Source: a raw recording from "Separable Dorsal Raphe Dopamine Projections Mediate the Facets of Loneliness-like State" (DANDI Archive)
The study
The authors ask how dorsal raphe dopamine input and 24 h of social isolation affect how central amygdala neurons represent social and non-social stimuli. Mice explored a three-chamber arena for 5 min, then for 10 min with an unfamiliar juvenile under one cup and a new object under another.

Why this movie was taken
It is one of many sessions comparing group-housed mice, with or without red light, and isolated mice; controls express tdTomato. Here, male DAT-Cre mouse C395 (intermediate rank), group-housed, has ChrimsonR in dorsal raphe dopamine neurons, and red light is delivered to their axons in the amygdala during the session. Central amygdala neurons express GCaMP7f (brighter when active), imaged by one-photon miniature microscope through a GRIN lens. Left: spatially filtered fluorescence. Right: the same field minus each pixel's 25th percentile in this clip. An outer ring is the lens rim; dark halos round active cells come from filtering. The 59.7 s clip (200 frames, 6 raw frames averaged, about 0.3 s each) starts 8.3 min into a 16 min recording, with juvenile and object present. Approach and light-pulse times are not given; no behaviour is shown. Scale not recorded; the authors motion-corrected the movie.

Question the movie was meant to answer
Which central amygdala neurons change activity, when and where in the field, in this session?

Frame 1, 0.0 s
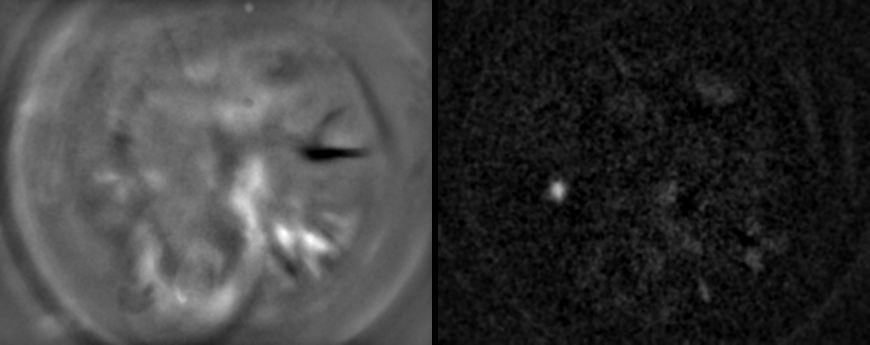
The central amygdala is a mostly GABAergic nucleus whose neurons inhibit one another as well as their downstream targets, so activity is often carried by small, competing sets of cells. Among its inputs are axons from dorsal raphe dopamine neurons; other work shows that some of these also release glutamate, and links them to the response to social isolation. In this group-housed male, red light can open ChrimsonR in those axons and drive release locally while a juvenile and an object are available. GCaMP7f reports the resulting calcium in amygdala neurons: spiking opens voltage-gated calcium channels, and the cell body brightens quickly, then fades as calcium is cleared. The experiment asks which neurons are recruited, and whether dopamine input changes that.

At the start, activity is sparse. One neuron, in the half of the field away from the bright tissue cluster, stands well above its own low level as a compact, soma-like spot, so it was already firing or had just fired. Steady bright tissue in the filtered view largely cancels after subtraction, so it probably reflects resting fluorescence rather than current spiking. Faint patches in and around that tissue could be weakly active cells, out-of-focus neuropil or residual motion. The trigger is unknown, since neither behaviour nor light pulses are shown.

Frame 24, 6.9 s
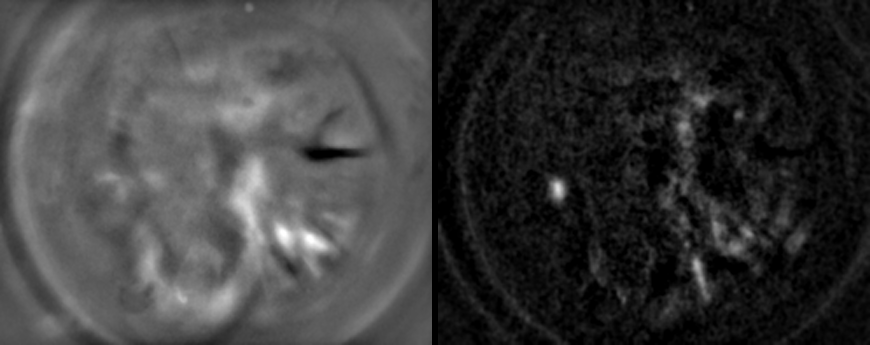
The first neuron has gone through one calcium transient and begun another, so it fires in separate episodes rather than continuously. Its soma dims to near its own baseline by about 4.5 s, then brightens again between 5.7 and 6.9 s. GCaMP7f usually decays within about a second after brief spiking, so the slower fade probably includes a tapering spike train as well as calcium clearance.

A second, smaller cell near the dark streak lights up at about 4.5 s while the first is quiet, and is already dim by 5.7 s, as expected from a brief burst. The two cells are therefore not simply driven together, but one alternation cannot show mutual inhibition.

At 6.9 s, signal also spreads through the bright tissue in elongated streaks. Dendrites or neuropil could be joining a shared input, but the lens rim and tissue edges stand out too, so brain movement probably contributes. The compact soma is the safer evidence of recruitment; whether social contact or red light triggered it remains unknown.

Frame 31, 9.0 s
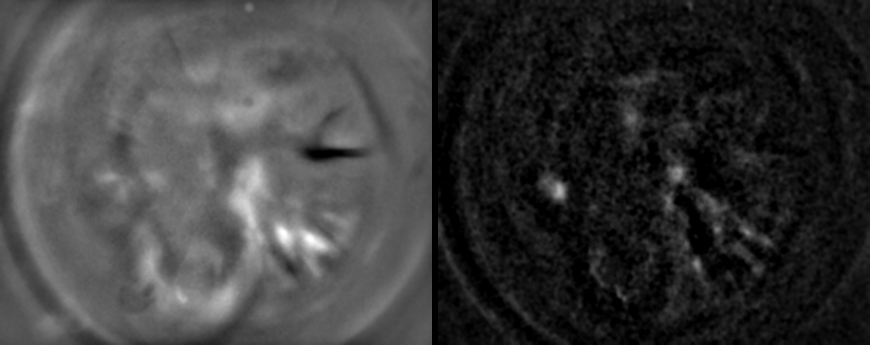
Activity is spreading from the first neuron to other cells rather than stopping altogether. The first soma climbs to a peak near 7.5 s, then fades gradually and is still well above baseline at 9.0 s. This is slower than GCaMP7f decay after a brief burst, so firing may have tapered off. From about 7.5 s, a dimmer patch appears against its side away from the bright tissue. The same side stayed dark during the first neuron's earlier transient, which favours a separate neighbour over a proximal dendrite. The two overlap in time, which suggests partly shared input.

Among the streaks of the finger-like cluster, a compact spot rises at 6.9 s, peaks near 7.2 s and falls by more than half by 8.4 s, as a short burst from a neuron would; its place on a bright edge leaves some doubt.

By 8.4 s, another compact spot strengthens at the upper end of the bright tissue column, and a fainter, diffuse patch emerges above it, possibly a deeper cell. Meanwhile, the elongated streaks weaken and rearrange along tissue edges, favouring movement over a sustained dendritic response. The column-top spot lies on such an edge, so it is only a candidate neuron.

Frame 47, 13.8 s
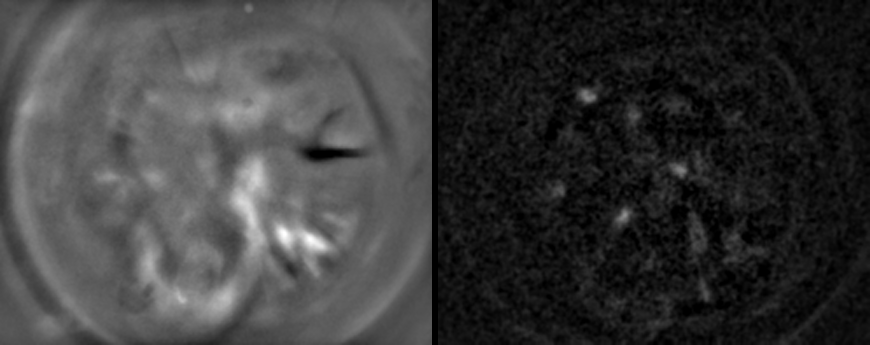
A new set of neurons takes over as the first one winds down. The first soma fades steadily after 9.0 s and at 13.8 s keeps only about a quarter of its peak. The decline has a time constant near 5 s, much like this cell's decline after its earlier transient (about 4 s), so slow calcium clearance in this cell is as plausible as continued sparse spiking. The patch beside it weakens through 10.5 s and is gone by about 12 s while the soma is still visible, which is compatible with a separate neighbour with a shorter burst.

Between 12.3 and 12.9 s, two well-separated cells switch on, one in the upper field and one between the first soma and the bright tissue column. Both remain active at 13.8 s; the lower one peaks at 13.5 s, slightly after the upper. Their near-synchronous onset suggests a shared input or release from inhibition, but one coincidence cannot tell these apart from chance.

The edge streaks largely subside by 12.9 s, as expected if movement settled, yet the compact spot atop the column persists. That makes it a stronger candidate neuron than I allowed earlier. The diffuse patch above it peaks near 9.6 s and then weakens slowly.

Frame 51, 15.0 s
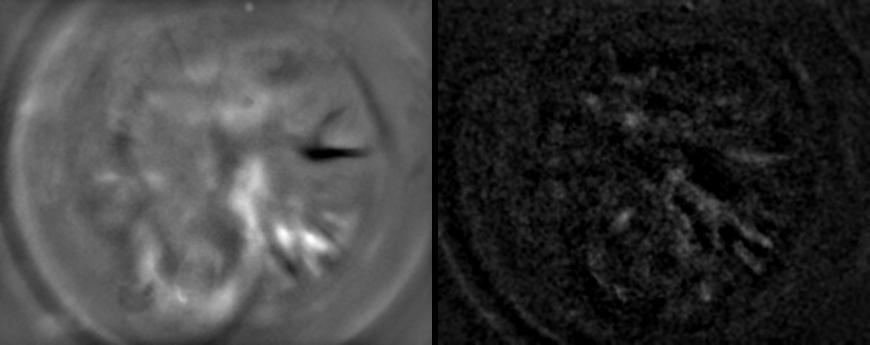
The paired cells are now winding down at different rates, so they share an onset but not a time course. The upper cell fades steadily from 13.8 s and is barely above background by 15.0 s, close to what calcium clearance would give once spiking stops. The lower cell dims more slowly and is still distinct, so it may have kept firing at a low rate, or may simply clear calcium more slowly. This weakens the case for a common drive controlling both throughout, though a shared trigger remains possible. The first soma also sinks into background, ending its long episode.

Just below and to the side of the upper cell, a weaker patch is still visible. It is the diffuse patch that appeared above the column near 8.4 s, now fading over many seconds; its sharper look at 15.0 s coincides with movement and is not clear evidence of a newly active neuron.

Branching streaks appear within one frame at 15.0 s along the bright tissue, beside the dark streak and at the lens rim. Such simultaneous change, including where there are no neurons, indicates brain movement rather than dendritic calcium, and makes the fading column-top spot hard to judge.

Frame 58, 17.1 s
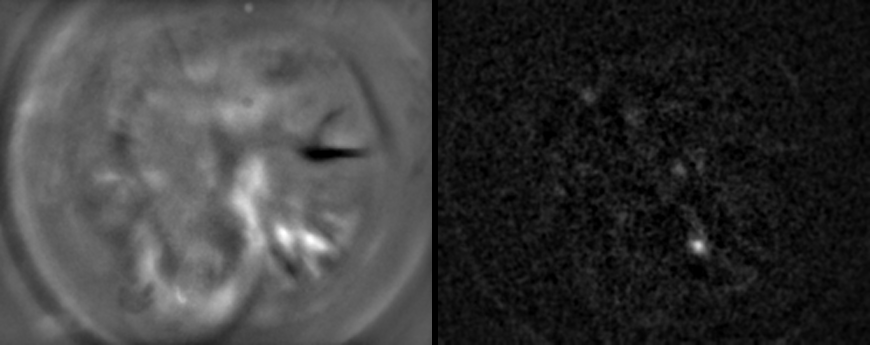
A new neuron is becoming the most active cell in the field, in the gap between the bright tissue column and the finger-like cluster. Its soma emerges among the streaks around 15.6 s and keeps brightening through 17.1 s. GCaMP7f rises faster than that after a brief burst, so firing was probably sustained or accelerating. The streaks and rim signal have nearly vanished by 16.5 s while this soma grows, so movement cannot explain its rise.

The column-top spot also stays compact once the tissue settles, dimming only at 17.1 s, which strengthens the case that it is a neuron. The lower of the earlier pair fades into background, and the diffuse patch beside the upper cell continues the slow decline it began near 10 s, so it adds no new burst. The upper cell itself is faintly distinct again, perhaps from a few renewed spikes.

Activity has therefore moved to a different cell, but one handover could reflect separate inputs as easily as inhibition between neurons.

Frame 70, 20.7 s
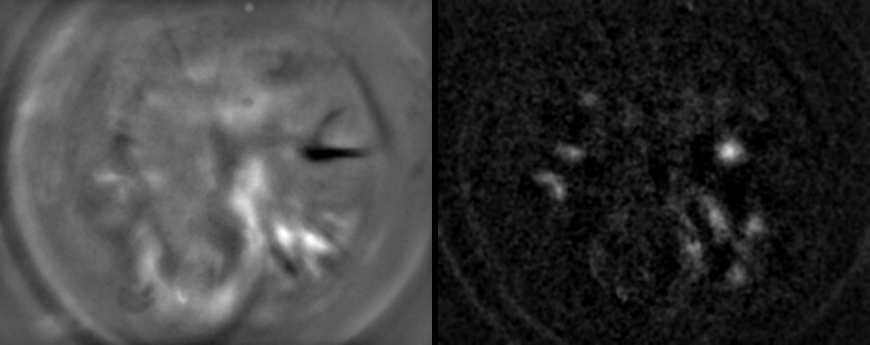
Activity broadens from single neurons into overlapping groups, weakening the idea of one cell handing over to the next. Between 17.7 and 18.3 s, a neuron beside the finger-like cluster jumps to the brightest signal in the field, while the first neuron, in the opposite half, starts a third transient at the same site as before; the gap neuron peaks at about the same time. The cluster cell then dims with a time constant near 2 s, while the first neuron rises more slowly, peaks near 19.2 s and declines. A shared input could start both, with each cell's own inputs and calcium handling setting its time course. The upper cell adds a brief transient at 19.5 s.

At 20.4–20.7 s, a second wave starts within about two frames: a bright soma at the blunt end of the dark streak, whose round shape and halo indicate real firing, a spot between the first neuron and the upper cell, a patch beside the first neuron, and patches around the cluster. Rim and edge signals return at the same time, so movement may contribute to the elongated ones. Arousal, juvenile contact or stimulated dopamine axons could recruit such groups, but the trigger is unknown.

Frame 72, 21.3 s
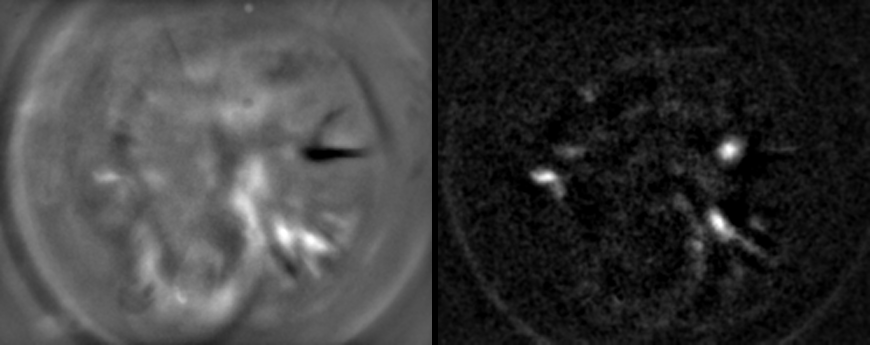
The second wave is narrowing to a few strongly active neurons rather than recruiting the whole field. The soma at the blunt end of the dark streak reaches its peak at 21.0 s, within 0.6 s of appearing, and is already a little dimmer at 21.3 s, so it fired one strong burst rather than holding a plateau. At the edge of the finger-like cluster facing the column, an elongated patch sharpens into a soma-sized signal that is still brightening, while fainter patches around the cluster dim. Inhibition from the stronger cells could do this, but so could briefer input or settling tissue.

In the opposite half, the bent signal resolves into two cells: the first neuron at its inner end is fading from its 19 s transient, while its neighbour at the outer end, close to the patch seen there at 8–11 s, brightens sharply. Different timing at the two ends favours separate neurons, although a slight tissue shift could blur the border between them.

A thin line now leaves the cluster-edge cell. It could be a dendrite filling with calcium, but it follows the cluster's border while lines also appear at the dark streak and rim, so movement remains at least as likely.

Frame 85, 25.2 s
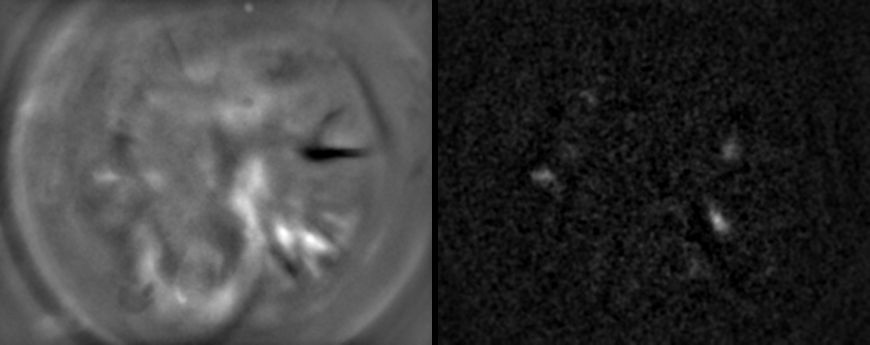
The second wave is fading as its three strongest neurons wind down together, so far without a new group. The soma at the blunt end of the dark streak fades furthest, from bright at 21.9 s to faint by 24.0 s; the cluster-edge cell remains the clearest at 25.2 s, at nearly half its peak, and the first neuron's neighbour is dim. Their time constants of about 3–4 s outlast GCaMP7f decay after a brief burst, so spiking may have tapered as a common drive weakened, or these cells may clear calcium slowly. The faint cluster patches do not rebound as the stronger cells fade, giving no support to my suggestion that those cells were suppressing them.

The upper cell interrupts the decline with a compact rise that starts near 22.8 s, peaks by 23.1 s and is still visible at 24.0 s, probably a small burst. It begins before the movement at 23.4 s, and a lingering soma signal would not come from that movement. The line from the cluster-edge cell is gone by 24.0 s although its soma persists, which favours movement over dendritic calcium.

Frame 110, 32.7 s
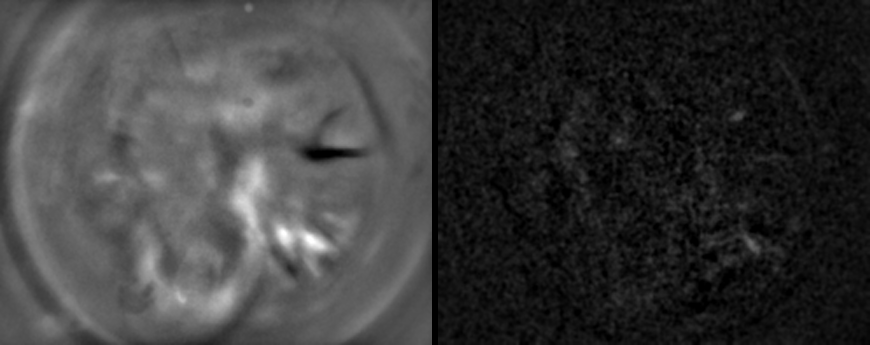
The network starts a third group of neurons before the second has finished, then becomes almost quiet. Between about 26.1 and 26.4 s, three cells rise together: the upper cell, the small neuron above the dark streak that fired at 4.5 s, and the lower cell between the first neuron's site and the column. The upper and lower cells also started together near 12.3 s, so their pairing is now a repeat, which makes shared input more likely than chance alone. The lower soma peaks near 27.6 s, and a neighbour of the cluster-edge cell joins from 27.3 s and peaks near 27.9 s. Old and new cells overlap, which fits partly shared inputs better than one group strictly silencing another.

The small dark-streak neuron is weak by 27.6 s, a short burst, then fires again near 32.1 s and is fading at 32.7 s. The other somata largely fade by 30.3 s, suggesting that drive has weakened.

Streaks and rim signal at 28.8 s indicate movement. An elongated cluster signal persists through the calmer 31.5 s frame, so it could be an active cell, although a lasting small tissue shift remains possible.

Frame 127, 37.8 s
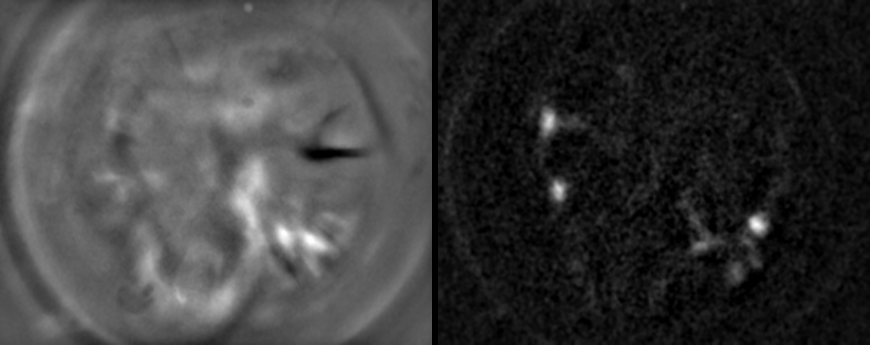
The quiet spell ends as a fourth group switches on, with neurons at opposite sides of the field firing together. In the half opposite the finger-like cluster, two compact somata begin to rise near 36.3 s and are brighter at 37.8 s, so spiking probably continued beyond a single brief burst. The upper one has not fired before in this clip; the lower one is the first neuron, in its fourth transient. At 37.5 s the round soma beside the cluster joins, the same cell that fired with the first neuron near 18 s. This staggered, distant recruitment fits shared input reaching cells of different excitability, and the repeated pairing strengthens that reading, but the trigger remains unknown.

A short arm beside the upper soma brightens with it. A faint signal was already creeping up there before the soma fired, so a neighbour is somewhat more likely than a proximal dendrite.

The small neuron above the dark streak starts another transient at 33.9 s, peaks at 34.2 s and fades as the pair becomes bright. In the gap between column and cluster, signal outlasts the movement at 35.4 s, so some may be real firing, but its changing branches follow tissue edges.

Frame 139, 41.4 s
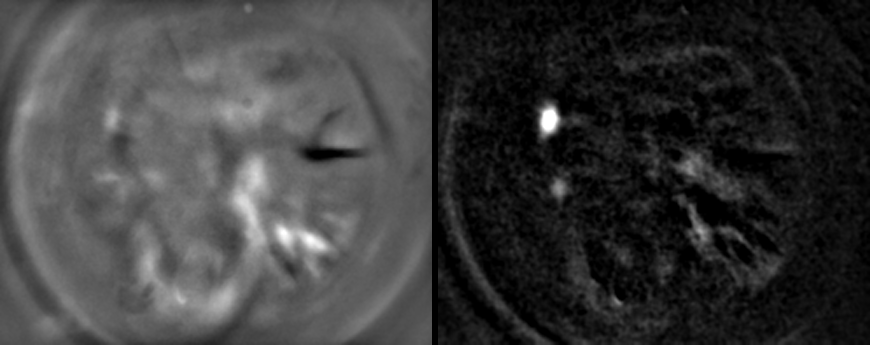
The fourth group splits up as one neuron escalates while its partners shut down, so a shared start again gives way to cell-specific firing. The upper soma of the pair brightens throughout, more than doubling between 37.8 and 41.4 s, and now stands out even in the filtered view. A rise lasting 5 s cannot come from one brief burst, so this cell is spiking strongly enough for calcium entry to keep exceeding clearance. Its lower partner, the first neuron, peaks near 38.7 s and then dims, while the round cluster soma fades from 37.8 s and is nearly gone by 40.2 s. Both decline at about the rates they showed near 18–21 s, when the upper neuron was silent, so lateral inhibition from the winner is not needed to explain their shutdown.

The short arm weakens as the upper soma brightens, which favours a neighbour over its dendrite, although the filtering halo may hide part of it.

A compact spot appears near the column's top with movement at 39.0 s yet remains until 40.8 s, consistent with a modest transient. It sits most of a soma-width from the earlier column-top spot, so it is probably a different cell. The broad streaks and rim signal at 41.4 s indicate renewed movement, not recruitment.

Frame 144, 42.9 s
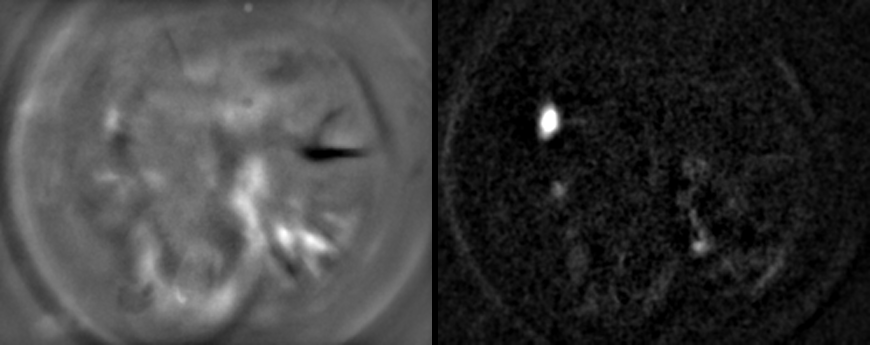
The upper neuron of the opposite-side pair reaches its peak while the rest of the fourth group fades, making this the most sustained strong response so far. Its soma climbs until about 42.6 s, some 6 s after onset, and is only just turning at 42.9 s, so spiking must have kept adding calcium until then. Prolonged excitatory input could do this, as could slow modulation that raises excitability, but the trigger is unknown. Its lower partner goes on dimming at the rate seen after its earlier transients, so its remaining light may be calcium still clearing rather than new spikes. The short arm remains faintly visible beside the intense soma but has been falling while the soma rose, which still leans toward a neighbour.

The gap neuron between column and cluster may be firing again. A compact spot forms at 42.6 s and brightens by 42.9 s while the surrounding streaks collapse, in the same place as the neuron that fired near 17 s, which favours real firing. The thin line leading to it is less certain, because it was already present during the movement. The patch near the column top fades along with the streaks, so much of it was probably movement.

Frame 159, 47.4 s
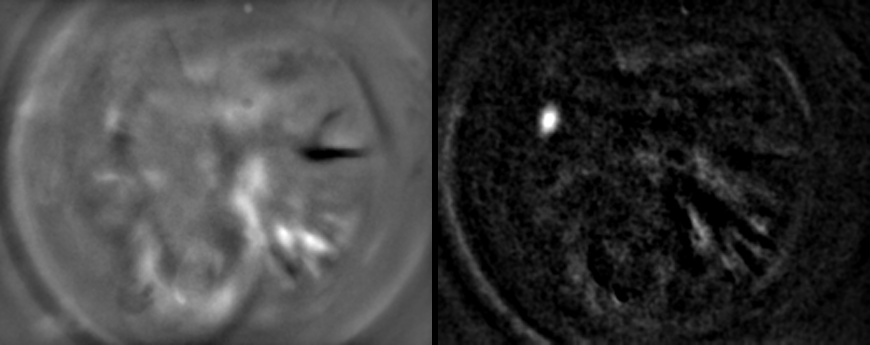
The dominant neuron of the opposite-side pair is past its peak but still well above baseline more than 10 s after it switched on, while a different cell fires only briefly. Its soma loses about a third of its peak signal by 47.4 s, though saturation of the change view hides much of this decline. The fall is several times slower than in the other neurons, so tapering spiking probably continues. The lower partner fades into background by about 46 s, so the pair's shared onset did not produce a shared duration.

The round neuron at the outer side of the finger-like cluster fires for a third time: absent at 44.1 s, it appears at 44.4 s, peaks by 44.7 s and has lost more than half its signal by 46.8 s. This fits a short burst followed by calcium clearance, and shows that the sustained neuron does not silence the rest of the field.

The gap spot peaks near 43.5 s and then fades gradually while merging with an elongated streak. A brief burst there is likely, but by 47.4 s parallel streaks through the cluster and a stronger rim signal point to brain movement, so its later part cannot be trusted.

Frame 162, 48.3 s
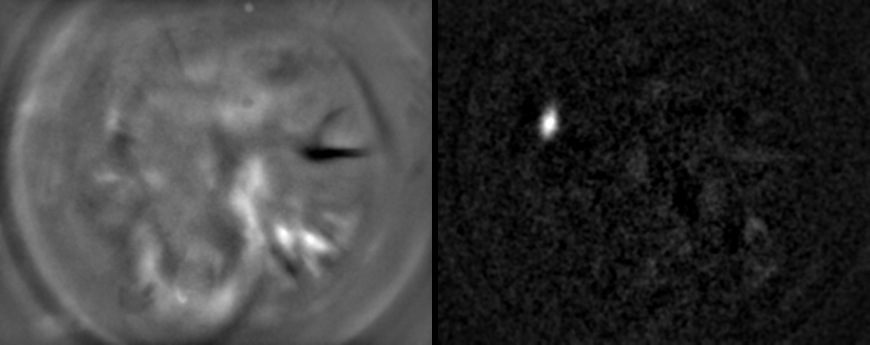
The dominant neuron is now almost alone in its firing, with most of the imaged network close to its own baseline. Its soma stays bright through 48.3 s, about 12 s after onset, at roughly 60% of its 42 s peak, so the taper is slow and spiking probably still replenishes much of its calcium. Prolonged drive to this one cell, or an intrinsic tendency to fire persistently, would fit better than input that keeps the whole population active.

The streaks through the cluster and the rim signal collapse together between 47.7 and 48.0 s. Calcium would not clear from many cells in step with the lens rim, so this confirms brain movement. The elongated gap streak goes with them, leaving a weak spot that is gone by 48.3 s, so no neuron is clearly firing there now. The faint patch at the cluster's outer side is the neuron that fired near 45 s, still fading; the patch near the column is too weak to call recruitment.

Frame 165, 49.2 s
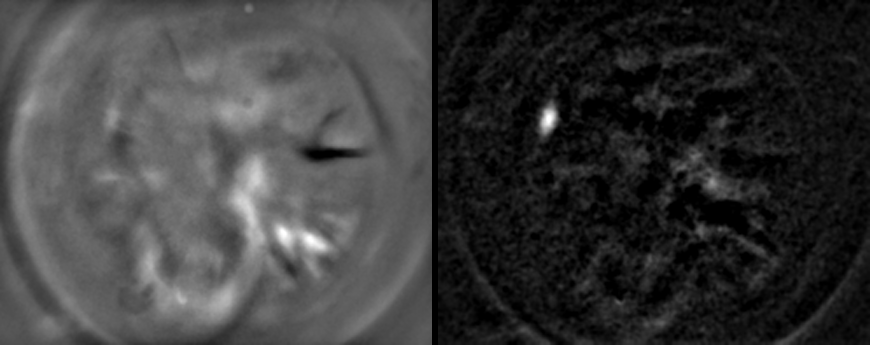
The dominant neuron is still firing about 12 s after it switched on, and no other neuron clearly joins it. Its soma stays bright through 48.9 s and is only slightly dimmer at 49.2 s, so spiking is probably declining slowly while still replacing much of the calcium that the cell clears.

Between the column and the finger-like cluster, a diffuse patch is faintly present at 48.3 s and a little stronger by 48.6–48.9 s, while the tissue is calm. It could be weak spiking in an out-of-focus neuron, perhaps the gap cell, but it is too faint to call recruitment.

At 49.2 s that patch gains a brighter core as streaks, dark borders and the lens rim appear together. The dominant soma also shifts slightly toward the upper field, as expected if the brain moved, so the patch's last brightening and the line along the cluster are not evidence of a network-wide response.

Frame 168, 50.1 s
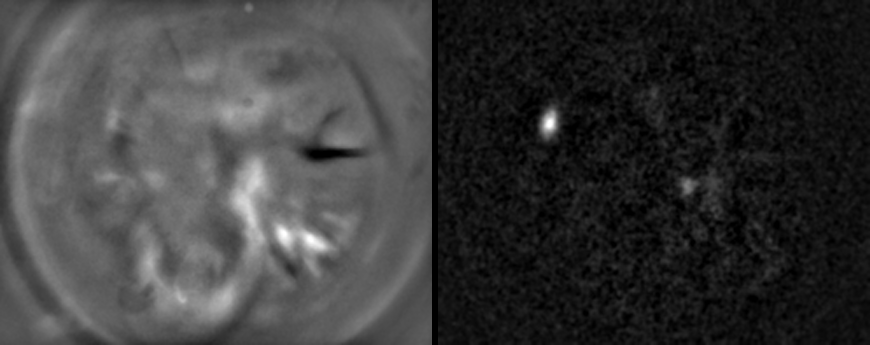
A second neuron is probably beginning to fire while the dominant cell continues, about 14 s after its onset. On the upper part of the bright tissue column, a compact, soma-sized spot is faint at 49.8 s and brighter at 50.1 s, after the streaks and rim signal have collapsed. Rising calcium in calm tissue fits new spiking better than movement. It lies about a soma-width below the earlier column-top spots, so it is most likely a different cell.

The diffuse patch in the gap beside it persists at 49.8 s, then weakens as the compact spot strengthens. This supports a weakly active, out-of-focus cell, although two frames cannot show that one suppresses the other.

At 49.5 s the gap signal briefly resembles a soma with branching dendrites, but its branches follow tissue borders and nearly vanish within 0.3 s, as movement would produce. The dominant soma settles back to its earlier position with little loss of brightness, so its spiking probably continues.

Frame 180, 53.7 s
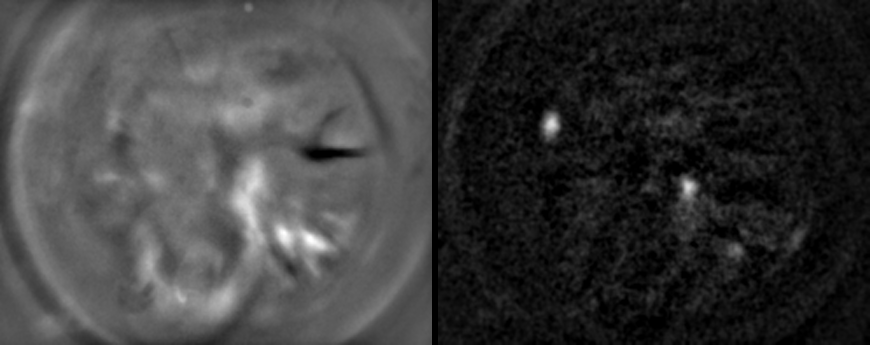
The column neuron is now firing persistently alongside the dominant cell, so sustained activity is no longer confined to one neuron. Its soma brightens from 50.1 to about 51.6 s and stays compact and bright through 53.7 s, in calm frames as well as moving ones. That outlasts GCaMP7f decay after a brief burst, so continued spiking is likely, and this confirms the cell I called probable. The dominant soma has fallen to about 40% of its 42 s peak by 53.7 s, about 17 s after onset, continuing its slow taper. The overlap lasts over 3 s, so any inhibition between them is incomplete.

The gap patch remains beside the bright column soma until about 51.9 s and then fades, which argues against immediate suppression by that soma.

A thin process below the column soma at 51.3 s resembles a dendrite, but it largely vanishes within 0.6 s while the soma stays bright and it follows the column, so movement is likelier. A small spot in the finger-like cluster appears at 53.7 s amid movement, at the site of the compact spot seen near 7 s. The repeat in one place makes a neuron more likely, but it is not yet certain.

